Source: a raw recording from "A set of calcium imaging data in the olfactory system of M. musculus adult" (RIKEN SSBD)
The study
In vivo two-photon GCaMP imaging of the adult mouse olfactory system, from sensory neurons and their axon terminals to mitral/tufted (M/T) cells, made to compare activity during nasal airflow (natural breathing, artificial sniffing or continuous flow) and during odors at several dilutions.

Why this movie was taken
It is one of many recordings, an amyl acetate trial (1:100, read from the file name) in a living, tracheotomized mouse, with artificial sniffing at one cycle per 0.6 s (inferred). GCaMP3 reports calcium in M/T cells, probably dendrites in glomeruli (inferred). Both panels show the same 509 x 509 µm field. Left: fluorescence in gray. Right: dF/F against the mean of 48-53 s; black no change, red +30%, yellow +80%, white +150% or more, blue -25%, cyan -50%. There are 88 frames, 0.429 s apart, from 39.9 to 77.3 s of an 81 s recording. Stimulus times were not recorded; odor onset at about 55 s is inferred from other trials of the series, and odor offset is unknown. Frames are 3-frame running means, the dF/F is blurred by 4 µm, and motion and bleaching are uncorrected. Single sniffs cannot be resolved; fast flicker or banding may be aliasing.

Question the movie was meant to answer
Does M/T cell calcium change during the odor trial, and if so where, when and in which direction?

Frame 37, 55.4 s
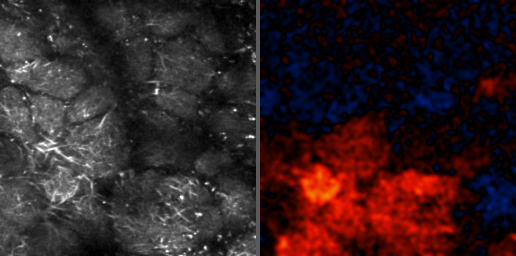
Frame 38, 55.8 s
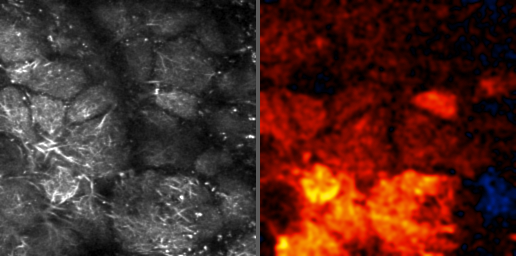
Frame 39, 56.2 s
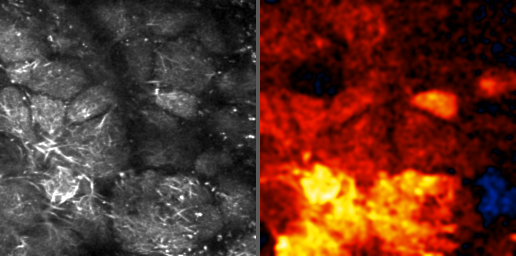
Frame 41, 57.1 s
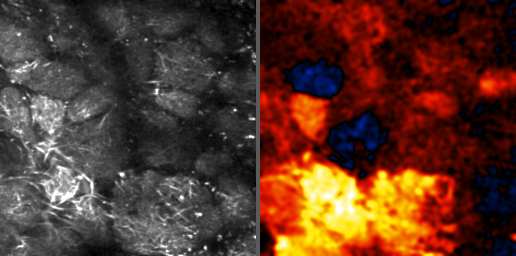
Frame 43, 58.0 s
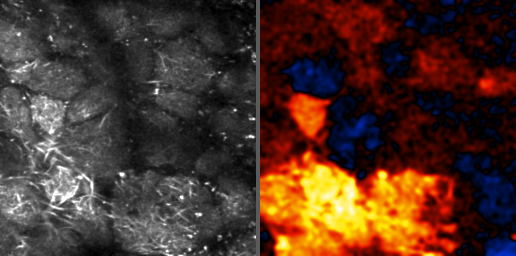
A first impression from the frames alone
Last on, last off: a slow-in, slow-out glomerulus that a receptor-affinity ranking does not explain. Seen: its M/T tufts are near reference at 55.8 s, when the adjoining strongest responder is at about +65%. They reach about +60% by 58.0 s and +70-75% near 61 s. After the apparent offset the strongest responder collapses by 68.3 s, but this one stays at +40-45% to about 73 s and is still near +25% at 77.3 s. Inference: if one concentration time course drove all glomeruli, a low-affinity glomerulus should be last on and first off, and a high-affinity one first on and last off. Last on and last off needs a slow process. Candidates are recurrent glomerular excitation, slow receptor or mucus kinetics, or a product accumulating in the nose. Esterases in nasal mucus are known to hydrolyse acetate esters, so a glomerulus tuned to the product (pentanol) would lag and linger; that link is a guess. GCaMP3 decay alone is unlikely, because neighbours lose their signal within about a second.

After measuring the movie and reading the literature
A late, lingering, sniff-locked smell response
In one mouse smelling amyl acetate, one small relay unit of the olfactory bulb switched on more slowly than its neighbours and stayed active for about ten seconds after most of them switched off, in all three trials examined, while its lingering signal still rippled at the rate expected from the artificial sniffs.

One glomerulus, in one field of one mouse, is late to respond to amyl acetate and late to stop, in 3 of 3 trials. The first reader saw this correctly. What causes it is untested: no receptor-terminal recording, odor timing, product odor or enzyme block exists here.

The unit sits at the left edge, beside the strongest responders. Four strong neighbours cross 10% of their peak at 55.0-55.2 s; it does so at 55.8-55.9 s and reaches half-peak 1.1-1.6 s after the adjoining unit. When three of those neighbours halve at about 67.5 s it keeps 80-83%, and 52-80% at 74-76 s. An unbiased pixel map finds only this patch both late on and late off; four smaller patches are late off alone. Drift is at most 0.3 px, few of its pixels saturate, its quadrants agree, and further frame averaging shifts a neighbour's half-peak by at most 0.1 s.

The tail is not passive. A 0.6 s sniff, itself inferred, should alias to 0.66 Hz. There the unit shows 0.2-0.8% before odor, 4.2-4.9% in the plateau and 3.6-4.3% in the tail, when the adjoining unit has 0.0-0.6%. Its phase differs from a neighbour in the same scan rows by 158-162 degrees in every trial. When the tail is halved, the sniff-rate peak beats all control frequencies in only 4 of 6 windows, so the claim rests on the whole tail. Indicator retention alone is disfavoured. A depolarised cell passing on an airflow signal is not.

The interpretation is partly supported. A fast shared concentration step ranked by affinity fails, but affinity joined to slow kinetics does not: a slow pool read by a sensitive receptor gives R2 0.91-0.98. One large neighbour shares part of the tail, and filtering its trace with one constant also fits well. I favour slow, sniff-gated peripheral drive (about 45%) over a circuit origin (30-35%).

The esterase idea (about 15%) has related support in print. In the nearest paper I opened, PMC13684750, ester products drive delayed, out-of-phase glomeruli. The phase difference fits; the delay of over a second, the ten-second tail and the ordinary depth of modulation do not obviously fit.

Prolonged M/T responses and post-odor activity are already reported. What remains new is this combination in one unit. The source paper could not be read, and the file name points to its Figure S4.

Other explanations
1. Circuit origin (slow recruitment, external tufted excitation, lifting of lateral inhibition, or persistent depolarisation with airflow input riding on it). About 30-35%. For: only M/T cells were imaged; M/T responses outlasting sensory input are reported (PMC6597857); T climbs while N1 and BL decline. Against: NMDA/AMPA blockade changed slow glutamate dynamics only modestly (PMC8578712). A tail with no sniff input at all is disfavoured; a sniff-gated circuit state is not excluded.

2. Metabolite of the ester. About 15%, counted within the peripheral account. For: ester-driven responses in acid-tuned glomeruli are delayed and out of phase (PMC13684750); T lags N2 by about 0.27 s if the sniff is 0.6 s, though an aliased phase can equally be a 0.33 s lead. Against: published delays are 50-200 ms, with weak sniff modulation; T lags by over 1 s, outlasts by about 10 s, and is modulated relative to its mean as much as N2 (about 0.05 each).

3. GCaMP3 decay or buffering alone. Under 5%: neighbours fall within about a second, and the tail is modulated.

4. Out-of-focus tissue, motion or bleed-through. About 5%: sharp border, uniform quadrants, sub-pixel shifts, different ripple phase. A second unit at another depth with the same outline is not excluded.

5. Affinity ranking on a fast shared concentration step. About 5%: one-time-constant filtering of N1 or N2 gives R2 0.77-0.93, against 0.96-0.99 with separate on and off constants. A one-constant filter of BR gives 0.91-0.98, which counts against a wholly private process. Affinity combined with slow kinetics is not excluded.

6. Airflow drive alone. About 5%: T has almost no ripple before odor.

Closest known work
Nearest: PMC13684750 (passages read; preprint). Nasal metabolism of esters gives glomeruli and their M/T outputs responses delayed by 50-200 ms, weakly modulated and out of phase. Same: ester odor, late glomerulus, phase difference, build-up over inhalations. Differs: mostly awake mice, far shorter delays; no seconds-long post-offset tail in the passages read. What is left as new: one unit that is late by over 1 s, lasts about 10 s after offset, and keeps its own sniff-rate phase in the tail.

PMC13066794 (passages read): M/T glomeruli have post-odor activity for seconds, but ON and OFF patterns are anticorrelated. R1 resembles that; T is active in both periods.

PMC6768483 (passages read): sensory input rise times differ between glomeruli by position and odor, amyl acetate included.

PMC6597857 (passages read): diverse M/T latencies and durations, some outlasting sensory input.

PMC8578712 (passages read): tonic and adapting glutamate input to M/T cells.

PMC3610170 and PMC6397952, passages read: sniff-linked M/T dynamics and concentration-decrement responses; no match to T.

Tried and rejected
- Drift (at most 0.3 px), saturation (2.5% of T pixels) and frame averaging (at most 0.1 s shift): rejected as causes.
- Bleed-through: N1 is near zero while T is high, and T's tail residuals do not follow N1 (-0.19 to 0.12) or BR (-0.29 to -0.39).
- One leaky filter: poor for N1 and N2 (R2 0.77-0.93), good for BR (0.91-0.98); BR shares part of the tail.
- Weak sniff modulation as a metabolite signature: not seen.
- Sniff-rate peak in half-tails: above all controls in only 4 of 6 windows.
- Uniqueness of the long tail: rejected; four other small patches are late off. Only late-on plus late-off is confined to T.
- Drop in T at about 76-77 s in all three trials: not explained.

